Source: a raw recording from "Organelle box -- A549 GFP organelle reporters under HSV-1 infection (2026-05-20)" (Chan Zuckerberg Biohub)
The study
Live A549 human lung adenocarcinoma cells, each well carrying one GFP-tagged organelle marker, were left uninfected or infected with mCherry-tagged herpes simplex virus 1 (HSV-1) at MOI 3 and imaged on a spinning-disk confocal every 3 h.

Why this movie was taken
It is one of 16 infected fields from well C2 with the MAP4 marker; 9 uninfected fields from well D2 are the control. The collection records organelles, cell shape, nuclei and virus signal together; nobody chose this field for what it shows. Top left: GFP-MAP4, marking microtubules, a maximum projection that may not span the cells' whole depth. Top right: label-free phase, reconstructed from brightfield. Bottom left: virus mCherry, which fills infected cells. Bottom right: Hoechst (DNA). The last three are single planes. There are 8 frames, at 0, 3, 6, 9, 12, 15, 18 and 21 h after virus was added; 0.349 µm per pixel. Fluorescence is shown with fixed contrast and gamma 0.7, and the brightest parts can saturate. Bleaching, drift and focus are not corrected. Cells can move, divide or detach unseen between frames. Fields of one well may overlap and are not independent replicates.

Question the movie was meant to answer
Over 21 h after HSV-1 is added, do the microtubule marker, cell shape, nuclei and virus signal change, and if so when and in which cells?

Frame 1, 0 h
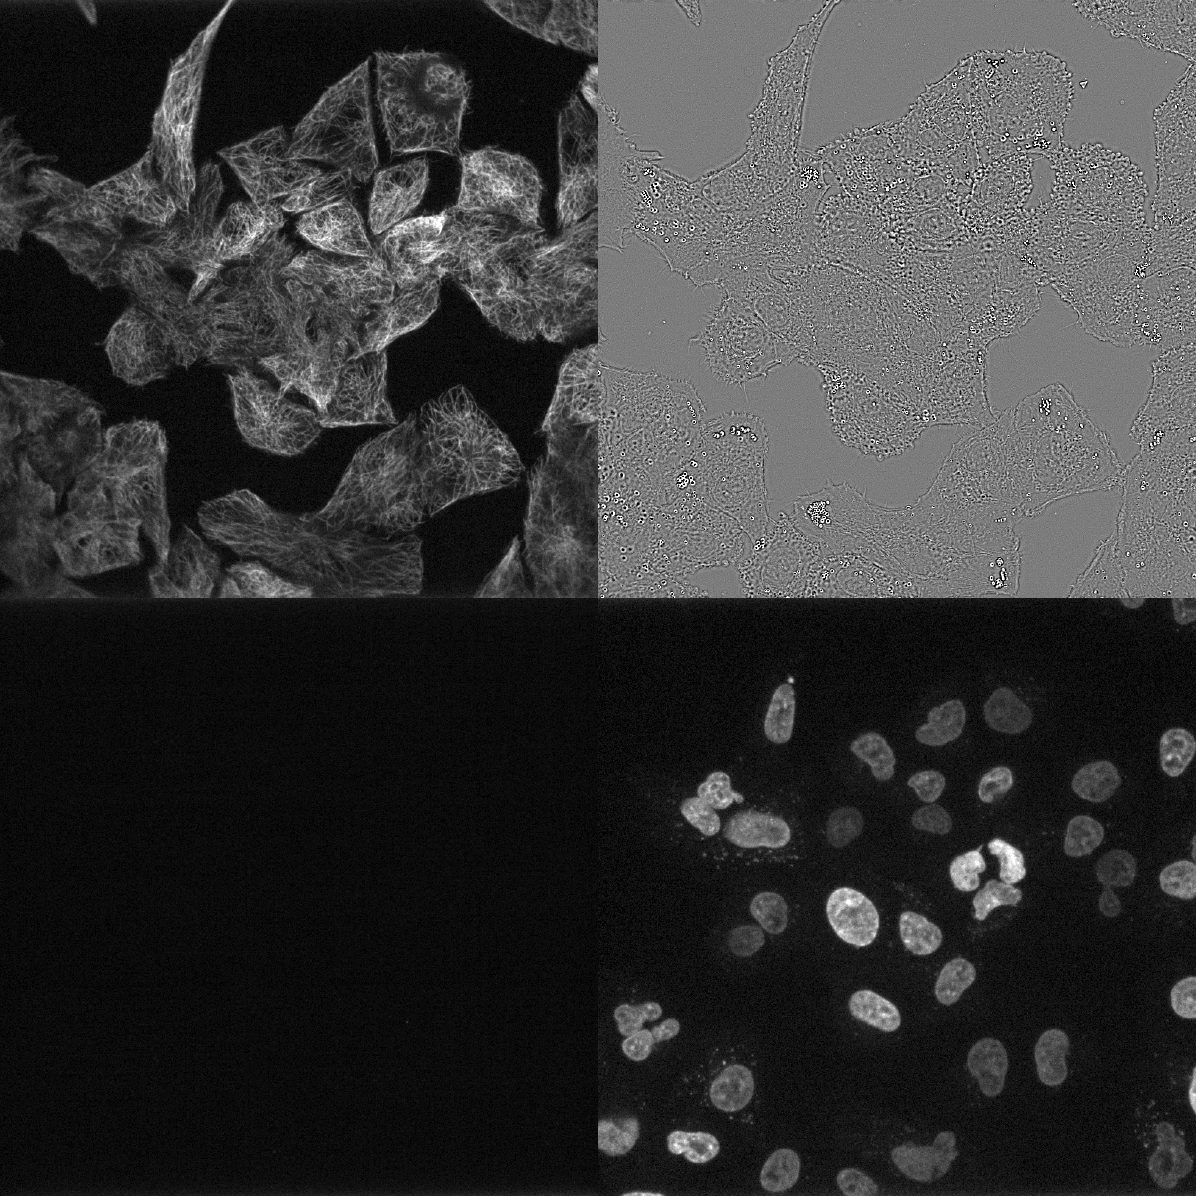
These A549 cells are in their pre-expression state: flat, spread and joined in epithelial islands, each holding an interphase microtubule array. GFP-MAP4 binds along the microtubule lattice, so it reports both the polymer and where MAP4 sits on it. Here it resolves fine filaments that curve through the cytoplasm to the cell margins, running lengthwise in the elongated cell at the island's upper edge. In cells generally, this network carries organelles and holds cell shape, and from other work incoming HSV-1 capsids ride dynein along it to the nucleus, where the viral DNA is transcribed and copied. The experiment asks whether the virus later remodels the tracks it arrived on.

No cell yet shows mCherry above background, as expected before viral genes have been expressed; this does not tell us which cells have taken up virus. At MOI 3, random uptake would leave roughly 5% uninfected, if the titre holds for these cells.

Most nuclei are smooth ovals with textured chromatin, but several cells already have lobed or fragmented-looking nuclei, probably division errors common in this cancer line. Those shapes, the uneven MAP4 levels between cells and the vesicle clusters in phase are therefore baseline, not infection effects. No clear mitotic cell is visible.

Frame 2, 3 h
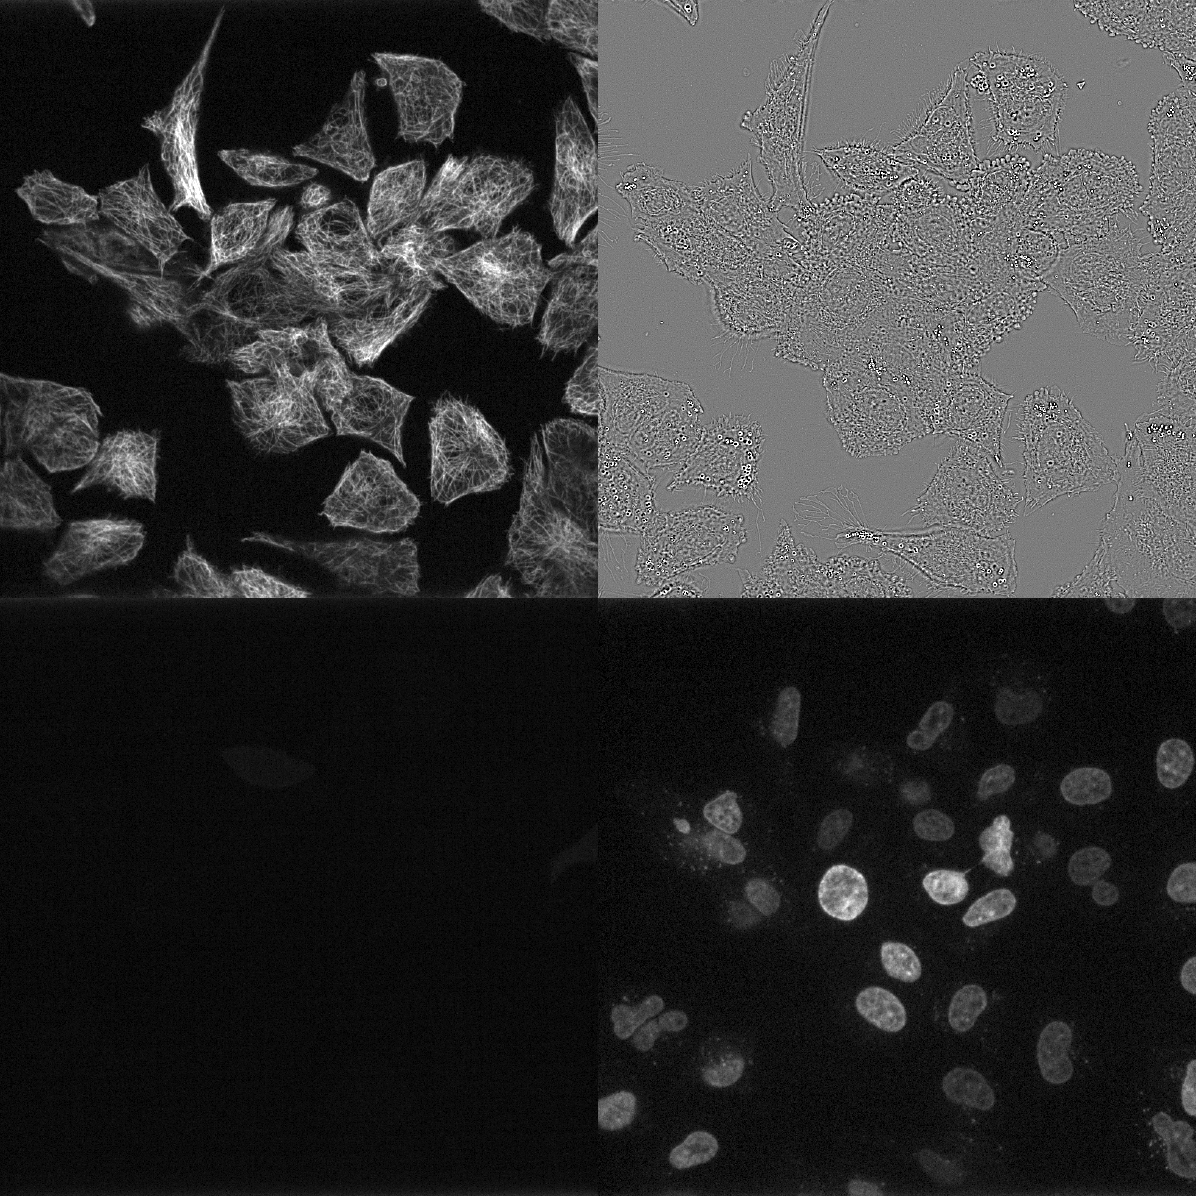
The cells are contracting and letting go of their neighbours, while their microtubule arrays stay intact. Cell-covered area has fallen from about 68% to 58% of the field. Two cells that shared a border below the main island now stand apart, and the elongated cell beside them has drawn in one end, leaving a thin tail and a fan of retraction fibres, the membrane tethers left where adhesions hold. Probably actomyosin tension now outweighs weakened junctions and adhesions. MAP4 still marks continuous filaments; they look brighter and denser, as expected when the same polymer is packed into a smaller footprint, though focus could contribute.

Viral gene expression is just becoming detectable: a lens-shaped cell at the island's upper edge and another at the field margin show faint mCherry. Contraction extends well beyond these two. An uninfected field in sharp focus at this hour keeps its cells spread and joined, so imaging alone does not explain it; probably exposure to the virus inoculum alters shape before the reporter is detectable.

Nuclei show no consistent remodelling; several are dimmer or blurred, which a single plane could cause as cells thicken.

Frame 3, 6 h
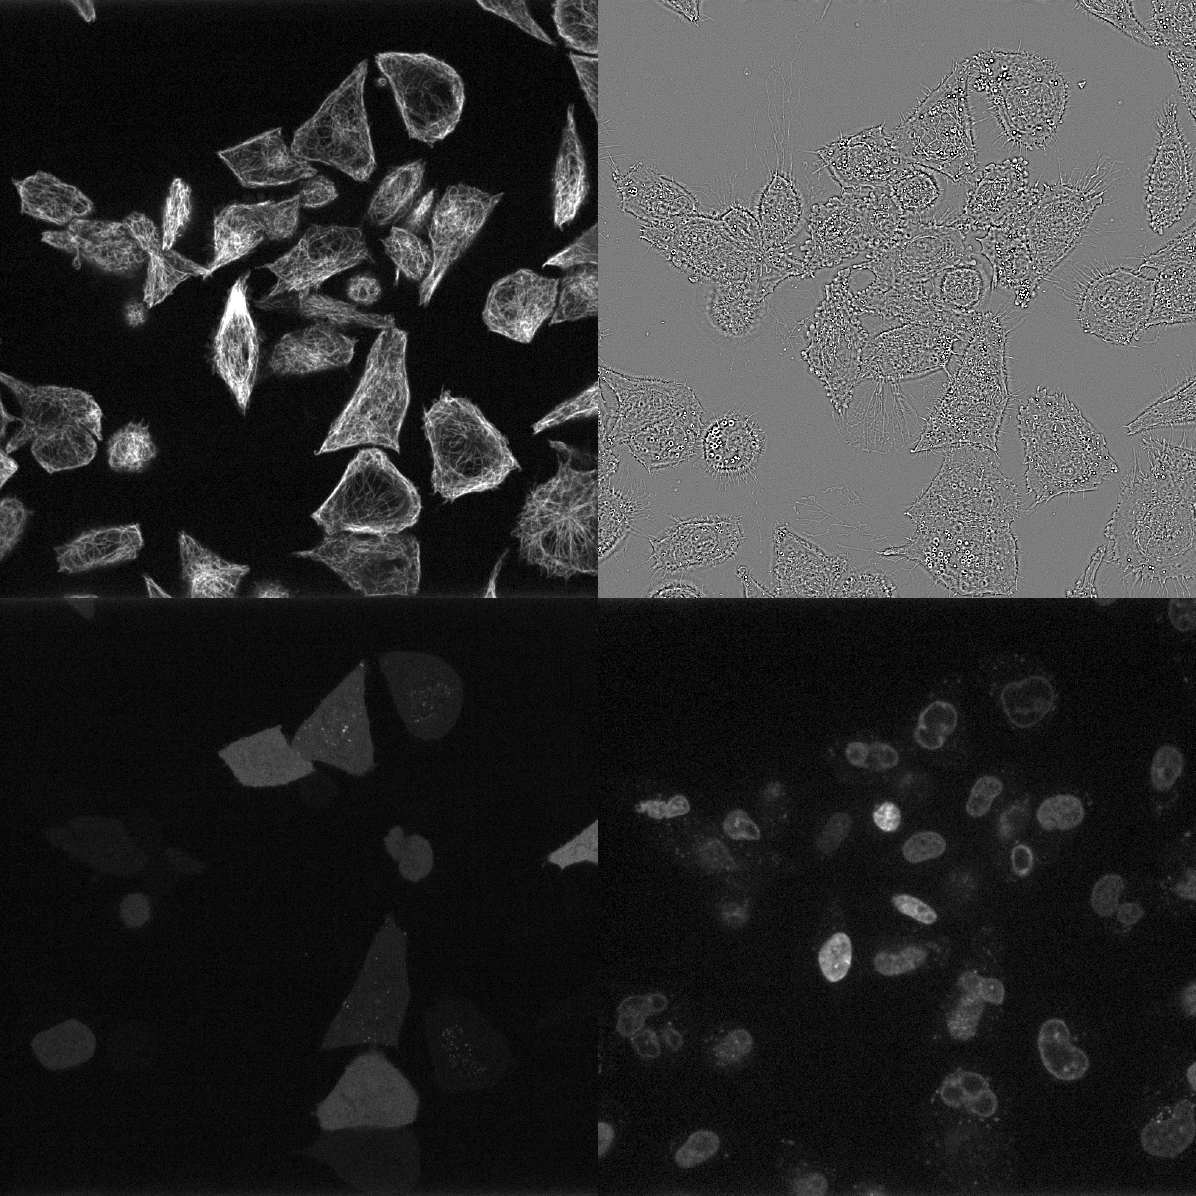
HSV-1 gene expression is now under way in roughly a dozen cells, and their nuclei are being reorganised. mCherry levels differ widely between cells, suggesting staggered infection. In several positive cells the DNA is drawn into a nuclear rim around a darker interior, clearest in the D-shaped cell at the island's top and the large isolated cell at its lower right. In other work growing viral replication compartments push host chromatin to the nuclear edge in this way [PMC5378911]. Both cells also show mCherry puncta, and nearly all of these lie inside the nuclear outline, so they are probably viral protein or capsid assemblies in the nucleus.

Microtubules persist but are redistributed: in those two cells and a positive neighbour, MAP4 filaments concentrate beneath the cell edge and thin out centrally. In the large isolated cell the edge has become about twice as bright as the centre, from near parity at 3 h. This suggests loss of radial, centrosome-focused organisation, though a shape change could contribute.

The island has broken up into separate cells with retraction fibres. Uninfected fields stay spread at 6 h, so the contraction goes with virus exposure. It still does not track the reporter: two tightly contracted spindle cells lack visible mCherry, while the early-expressing lens-shaped cell has widened.

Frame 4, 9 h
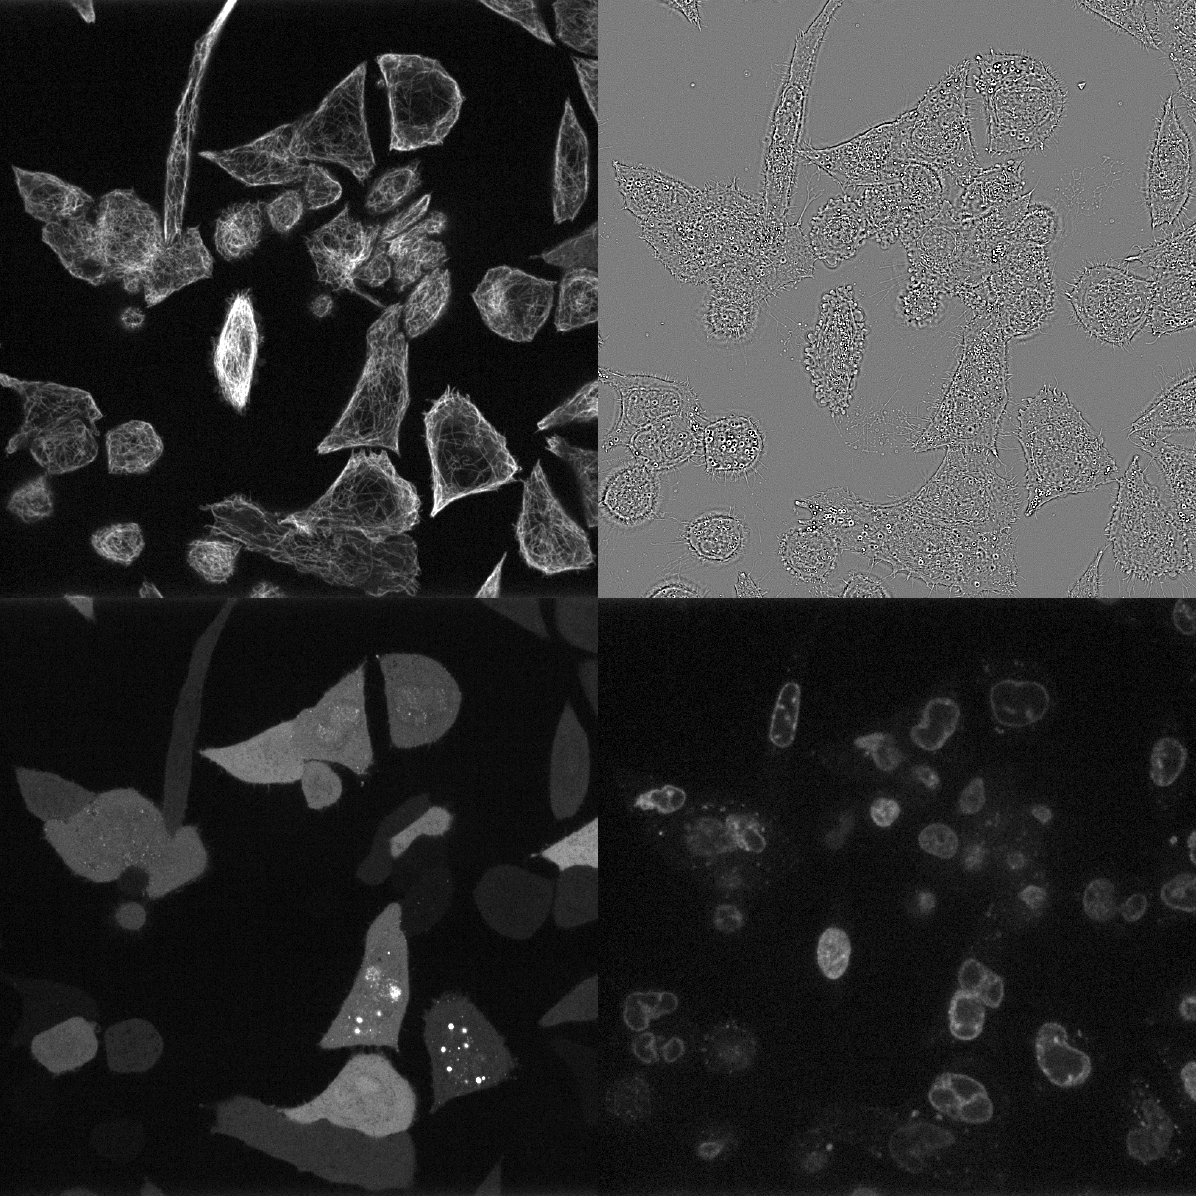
HSV-1 gene expression has spread to about twice as many cells and intensified in those that started early, which fits infections progressing at different rates. Rimmed, hollowed chromatin is now evident in more mCherry-positive cells, consistent with expanding replication compartments. The bright spindle cell in the middle, still without visible mCherry, keeps textured chromatin and dense MAP4 filaments.

Microtubule remodelling has advanced in the large isolated cell: bundles line its edge, while only sparse, curled filaments cross its centre. This cell and the wedge-shaped one beside it now hold mCherry bodies up to about 4–5 µm across, too big for single virions. Most lie inside the nuclei, many against the chromatin rim, so they are probably aggregates of tagged viral protein or packed assembly sites rather than cytoplasmic vesicles.

Several positive cells are extending again. One tightly contracted spindle cell from 6 h appears to have re-elongated along its retraction fibres and now shows faint mCherry, so its earlier negativity did not mean it was uninfected. Contraction was therefore partly reversible, while some mCherry-negative cells remain compact. A broad cell next to the bright spindle cell has left its place, with only its fibre footprint remaining; it detached or was pulled into the central group.

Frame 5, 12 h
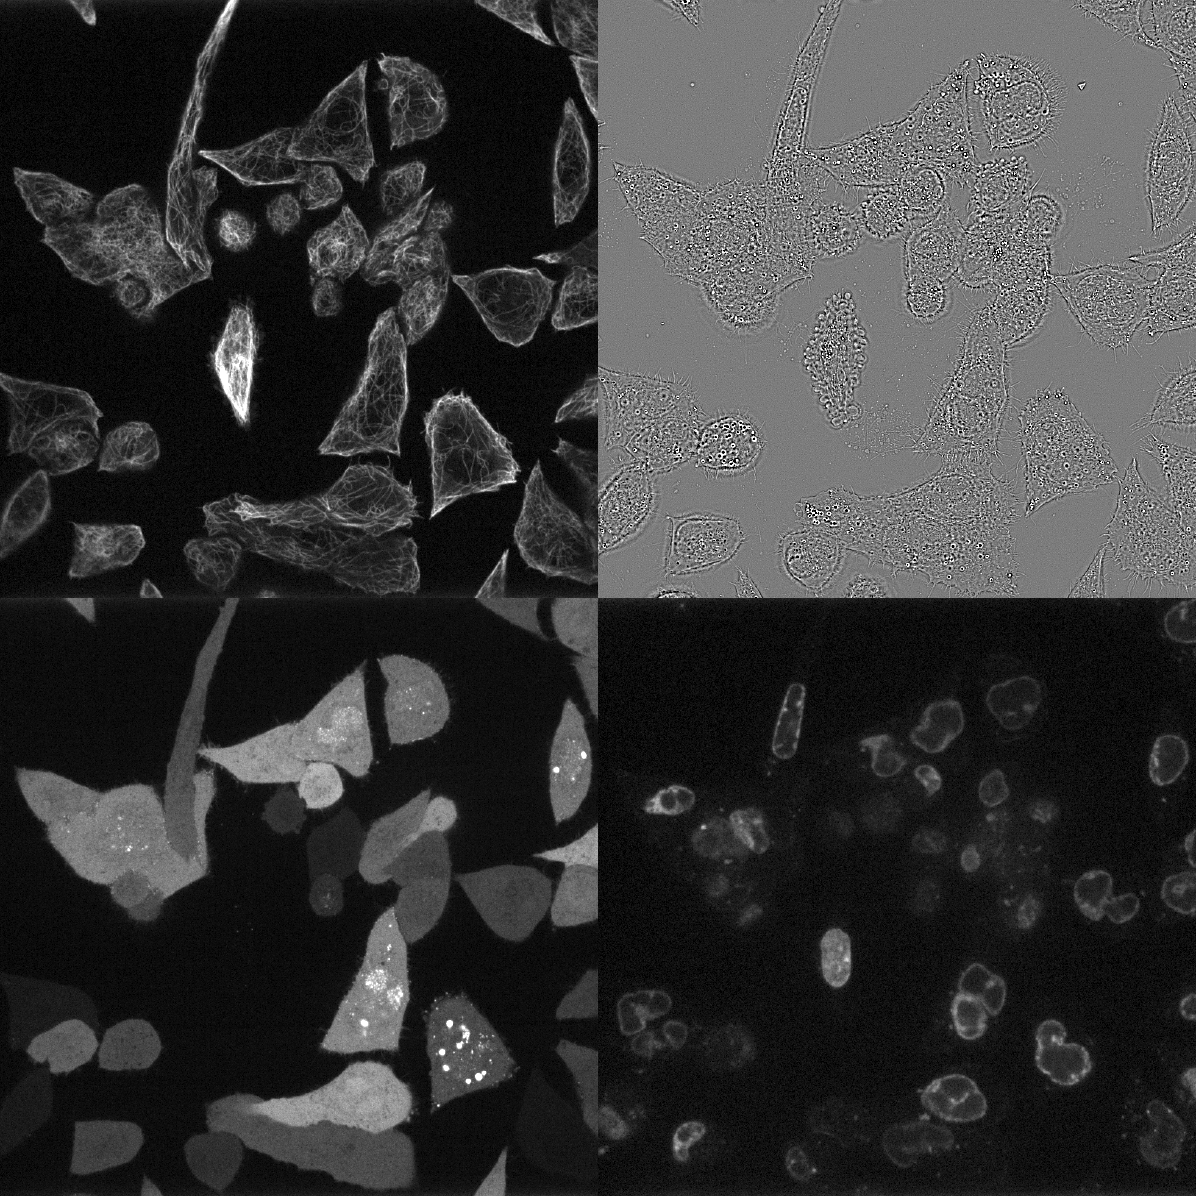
HSV-1 gene expression has now reached almost every cell, as expected at MOI 3 if entry was widespread but onset staggered. Several compact cells that lacked or barely showed mCherry at 9 h, including those below the left-hand island, have switched it on and spread again, so in them contraction was a reversible state that preceded detectable expression. Recovery is limited: the cells still cover far less of the field than at 0 h. Three cells remain dark: two compact cells near the island's centre and the bright spindle cell in the middle. The spindle cell has only a few mCherry specks near one end, evenly filled chromatin, dense MAP4 filaments and an increasingly blebbed surface. It may be uninfected, blocked early or stressed.

In earlier-expressing cells, chromatin remains confined to rims and strands. Their MAP4 arrays look sparser, with long, curved filaments skirting the nucleus. The large isolated cell shows its strongest edge bundling, with edge MAP4 nearly four times the centre; microtubules are being rearranged, not lost. mCherry bodies have multiplied there and newly appeared at the chromatin rim of the spindle cell at the right margin, while in the upper triangular cell granular mCherry fills the nucleus more strongly than the cytoplasm, so viral protein is accumulating where viral DNA is copied.

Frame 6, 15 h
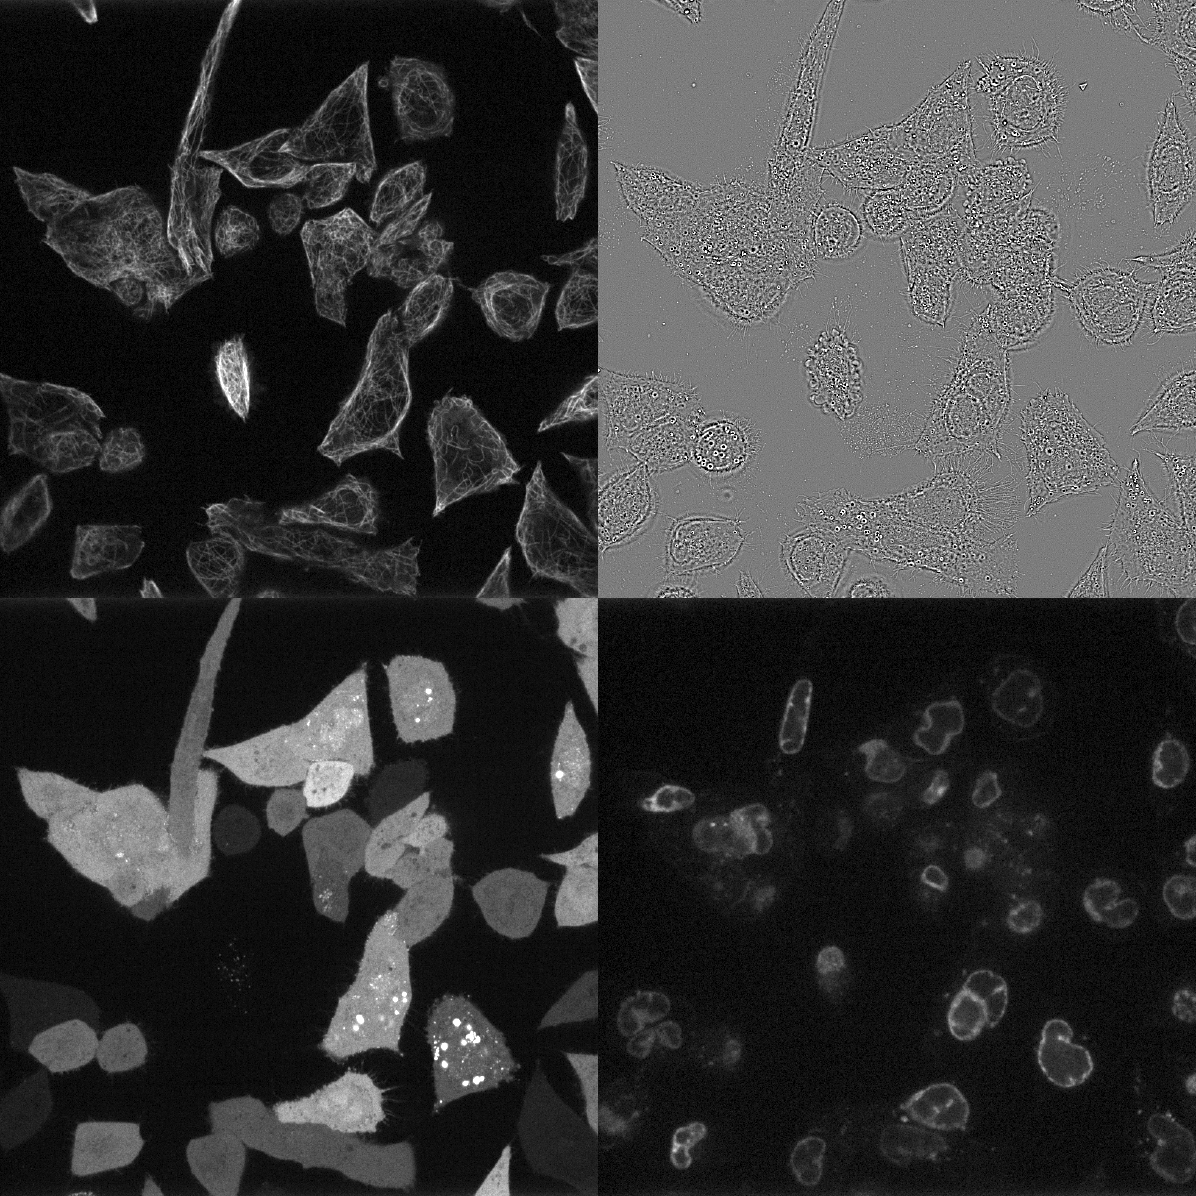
HSV-1 infection is moving into a late phase, with mCherry bodies growing in some nuclei and some early-expressing cells pulling in again. In the D-shaped cell, small nuclear granules have given way to fewer, larger bodies, which suggests fusion or continued growth of aggregates. The large isolated cell gains bodies too, some now just outside the nuclear rim, while those in the central triangular cell, already large, do not increase. The D-shaped cell has become squarer, and the bright cell in the lower pair has withdrawn, leaving a fan of retraction fibres. Another, on the right, has rounded, with MAP4 filaments now curving around its nucleus. Polymer persists throughout, but the large isolated cell's edge bundles have dimmed by about a third while its centre has not, so the earlier edge concentration is starting to come apart.

Two compact cells near the island's centre have only now become faintly positive. The bright spindle cell has shrunk by over a third and carries scattered mCherry specks with almost no cytoplasmic fill. These could be attached or engulfed virus, debris, or the first products of its own infection. Its smaller, blurred nucleus could reflect decline or focus.

